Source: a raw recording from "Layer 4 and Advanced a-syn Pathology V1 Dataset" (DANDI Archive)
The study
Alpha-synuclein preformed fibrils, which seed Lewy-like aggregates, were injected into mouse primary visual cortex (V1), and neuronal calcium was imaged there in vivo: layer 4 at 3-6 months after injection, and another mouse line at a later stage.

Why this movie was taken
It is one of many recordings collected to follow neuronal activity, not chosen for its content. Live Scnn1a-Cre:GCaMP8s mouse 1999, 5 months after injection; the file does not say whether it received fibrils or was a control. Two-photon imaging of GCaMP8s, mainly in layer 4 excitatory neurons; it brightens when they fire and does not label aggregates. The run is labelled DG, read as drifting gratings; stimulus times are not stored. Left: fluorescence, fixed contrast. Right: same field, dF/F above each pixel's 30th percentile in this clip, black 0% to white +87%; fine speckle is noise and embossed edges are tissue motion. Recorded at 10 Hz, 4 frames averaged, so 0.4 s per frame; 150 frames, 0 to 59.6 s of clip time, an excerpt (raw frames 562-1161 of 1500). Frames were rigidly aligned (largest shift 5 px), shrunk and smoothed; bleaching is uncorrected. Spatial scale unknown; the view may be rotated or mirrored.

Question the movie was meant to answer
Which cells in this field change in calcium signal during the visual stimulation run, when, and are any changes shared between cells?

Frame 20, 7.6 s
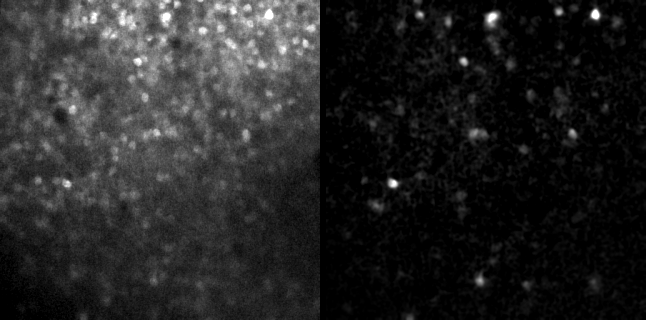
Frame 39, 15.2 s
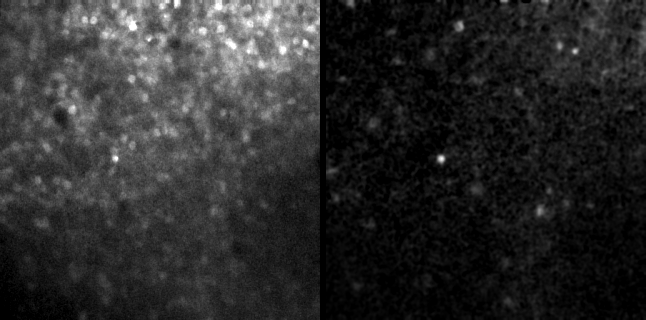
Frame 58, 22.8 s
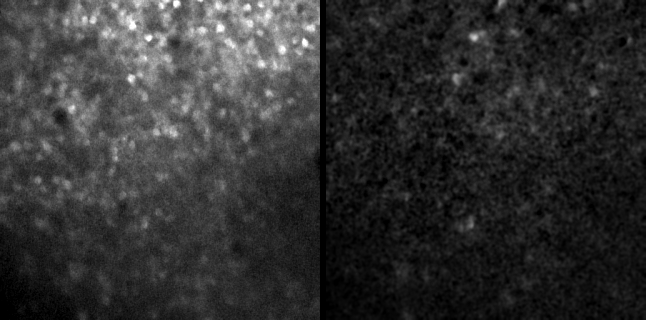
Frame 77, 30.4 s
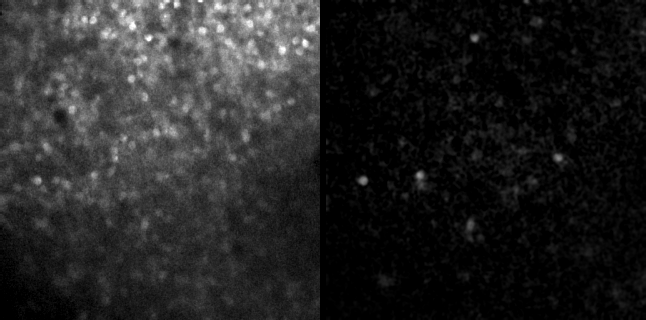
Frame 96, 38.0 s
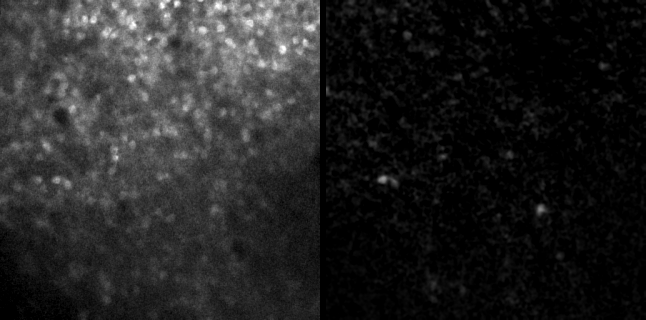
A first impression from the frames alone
Soma onsets, rather than their amplitudes, may be locked to one part of the 4 s cycle. Single somata follow the 4 s cycle only weakly overall, but onset times already in the notes bunch when folded at 4 s. Onsets at 2.4, 6.4, 10.4-10.8, 19.2, 30.8, 42.4, 46.8, 50.8, 54.0, 55.6 and 58.4 s all fall about 2.0-3.6 s into the block, after the steep field-wide fall near 1.2 s. Exceptions include 24.8, 29.2 and 32.4-32.8 s. Paced input could gate when a cell starts while local circuits or tuning set how long it lasts, and long variable bouts would then hide the locking from a correlation measure. The notes picked these onsets by eye, and the shared background rise can itself lift cells into view, so this is a hypothesis.

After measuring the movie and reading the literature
Neuron onsets follow background glow, not the clock
The whole field brightens and dims every 4 seconds during the visual stimulation run, but in this movie the start times of individual neurons do not gather in the proposed part of that cycle, and their apparent clustering fades as the surrounding glow is subtracted.

What could not be tested comes first: stimulus times are not stored, only 15 cycles are available, and the one spontaneous run is from another mouse.

The whole field in this visual cortex recording rises and falls every 4 s. The rhythm is present in four of four other grating runs and absent from the spontaneous run. Its troughs fall at similar times counted from run start, so a stimulus schedule is the likely pacemaker, by inference.

The proposal was that neurons start firing in one part of this cycle. The list looks suggestive, with 12 of 16 times at 2.0-3.6 s, but the window came from the list (p about 0.03), and the field was rising at all 12.

Automatic detection in 311 cell-sized regions does not find the excess. Uncorrected, 55% of 687 onsets lie in the window against 50% expected (p=0.26). After subtraction it is 345 of 645, 272 of 538 or, with motion removed, 201 of 424, depending on the strength of correction, none significant. Onsets do depend on phase in some way before correction (p=0.012) and after light correction (p=0.027), but no longer at slope 1.0 or with the fitted slope. Since 96% of uncorrected onsets occur during a neuropil rise, against 49% of frames, the shared rise is the simplest cause.

Several results go against a flat negative. In one of four other grating runs, rec_16238780, the matching window holds 438 of 719 onsets at slope 1.0 (p=0.003), falling to 316 of 584 (p=0.10) after fitted subtraction and motion removal. Another, rec_16238729, keeps phase structure at a different phase whatever the correction. Locking of 20% of events would usually be missed. A minority of stimulus-locked cells is therefore possible, as ordinary grating responses would give.

Mean activity is slightly better locked than onsets: 36 of 311 somata here after neuropil and motion regression, against 8 of 200 background spots. The other grating runs give 28/378 to 78/297 somata, but up to 37/200 background spots too. Much of this is not specific to somata, so I do not claim that amplitude rather than onset is locked.

A reliable, coherent grating response in neuropil beside variable somata is already known in layer 2/3 (PMC5519560), and layer 4 cells respond widely to gratings (PMC7092962). The record has no onset-phase result and no source paper was found. Fibril status is unknown, so nothing here bears on alpha-synuclein. For this movie I judge the listed clustering to be shared background plus selection, about 80% likely.

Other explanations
1) Somata gated at 2.0-3.6 s in this movie: about 5%; 201/424 to 345/645 in window, all non-significant. 2) Weak stimulus locking of a minority of cells, different in phase between runs: about 50% that some exists, compatible with the main account. For: rec_16238780 and rec_16238729 above; 4 s-locked mean activity after neuropil-lag and motion regression in 36/311, 68/305, 28/378, 65/321 and 78/297 somata of the five grating runs, 11/330 spontaneous. Against it being soma-specific: matched background spots lock too, 8/200, 22/200, 6/200, 22/200 and 37/200, spontaneous 8/200, so the somatic excess is only about 4-11 percentage points. This is amplitude locking, not onset locking. 3) Two onset volleys per cycle: 2 s harmonic pooled over five grating runs p=0.0015 uncorrected, residual p=0.01 only at the lowest threshold. 4) Focus/motion: image sharpness is itself 4 s-locked in 5 of 5 grating runs (p=0.005) and not in the spontaneous run (p=0.84); in the main movie x-shift is also weakly locked (p=0.035). Sharpness follows brightness, so this does not prove motion; regressing all of it does not create or restore a window excess. 5) Additive light leak: unlikely; modulation is proportionate in dark and bright tissue (SD 1.9 on 36; 14.9 on 228).

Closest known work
PMC5519560 (opened, passages) is nearest: neuropil responses to moving gratings in mouse V1 are strongly modulated, more reliable than neighbouring somata and coherent to at least 200 um; it urges correction. Same: reliable shared neuropil cycle, variable somata. Differs: layer 2/3, OGB/GCaMP6s, known stimulus times, no onset-phase test in the passages read. Left as new: nothing established. PMC7092962 (opened, passages): about 90% of layer 4 neurons respond to drifting gratings after neuropil correction; known stimulus times. PMC8643497 (abstract opening only): cortical circuit dysfunction after striatal alpha-synuclein seeding; no onset-phase link seen.

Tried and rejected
Could not be run: the full 1500-frame run, trial identity or stimulus times (not stored), and a spontaneous run from this mouse. Circular shifts of the whole raster leave 4 s phase concentration unchanged because the clip is exactly 15 cycles, and per-cell shifts break synchrony, so each 4 s block was rotated. Slopes 0, 0.7, 1.0 and fitted, three thresholds, motion regression and background control spots were compared; slope 0.7 leaves locked somata in phase with neuropil (98% correlated above 0.5). A check stopped on an error and is used only for printed results. PROCESSING: 4-frame averaging sets 0.4 s phase bins and cannot make a 4 s period, absent from the equally processed spontaneous run; rigid alignment leaves residual shifts of 0.1-0.26 px SD; the dF/F panel shows the shared rise and so can lift cells into view; a 15-cycle excerpt limits power. Ceiling pixels are 0.1%. A scan put 4.0 s 2nd of 95 periods for raw onsets, 18th after fitted subtraction, though the top subtracted periods are 4.2 and 4.1 s.

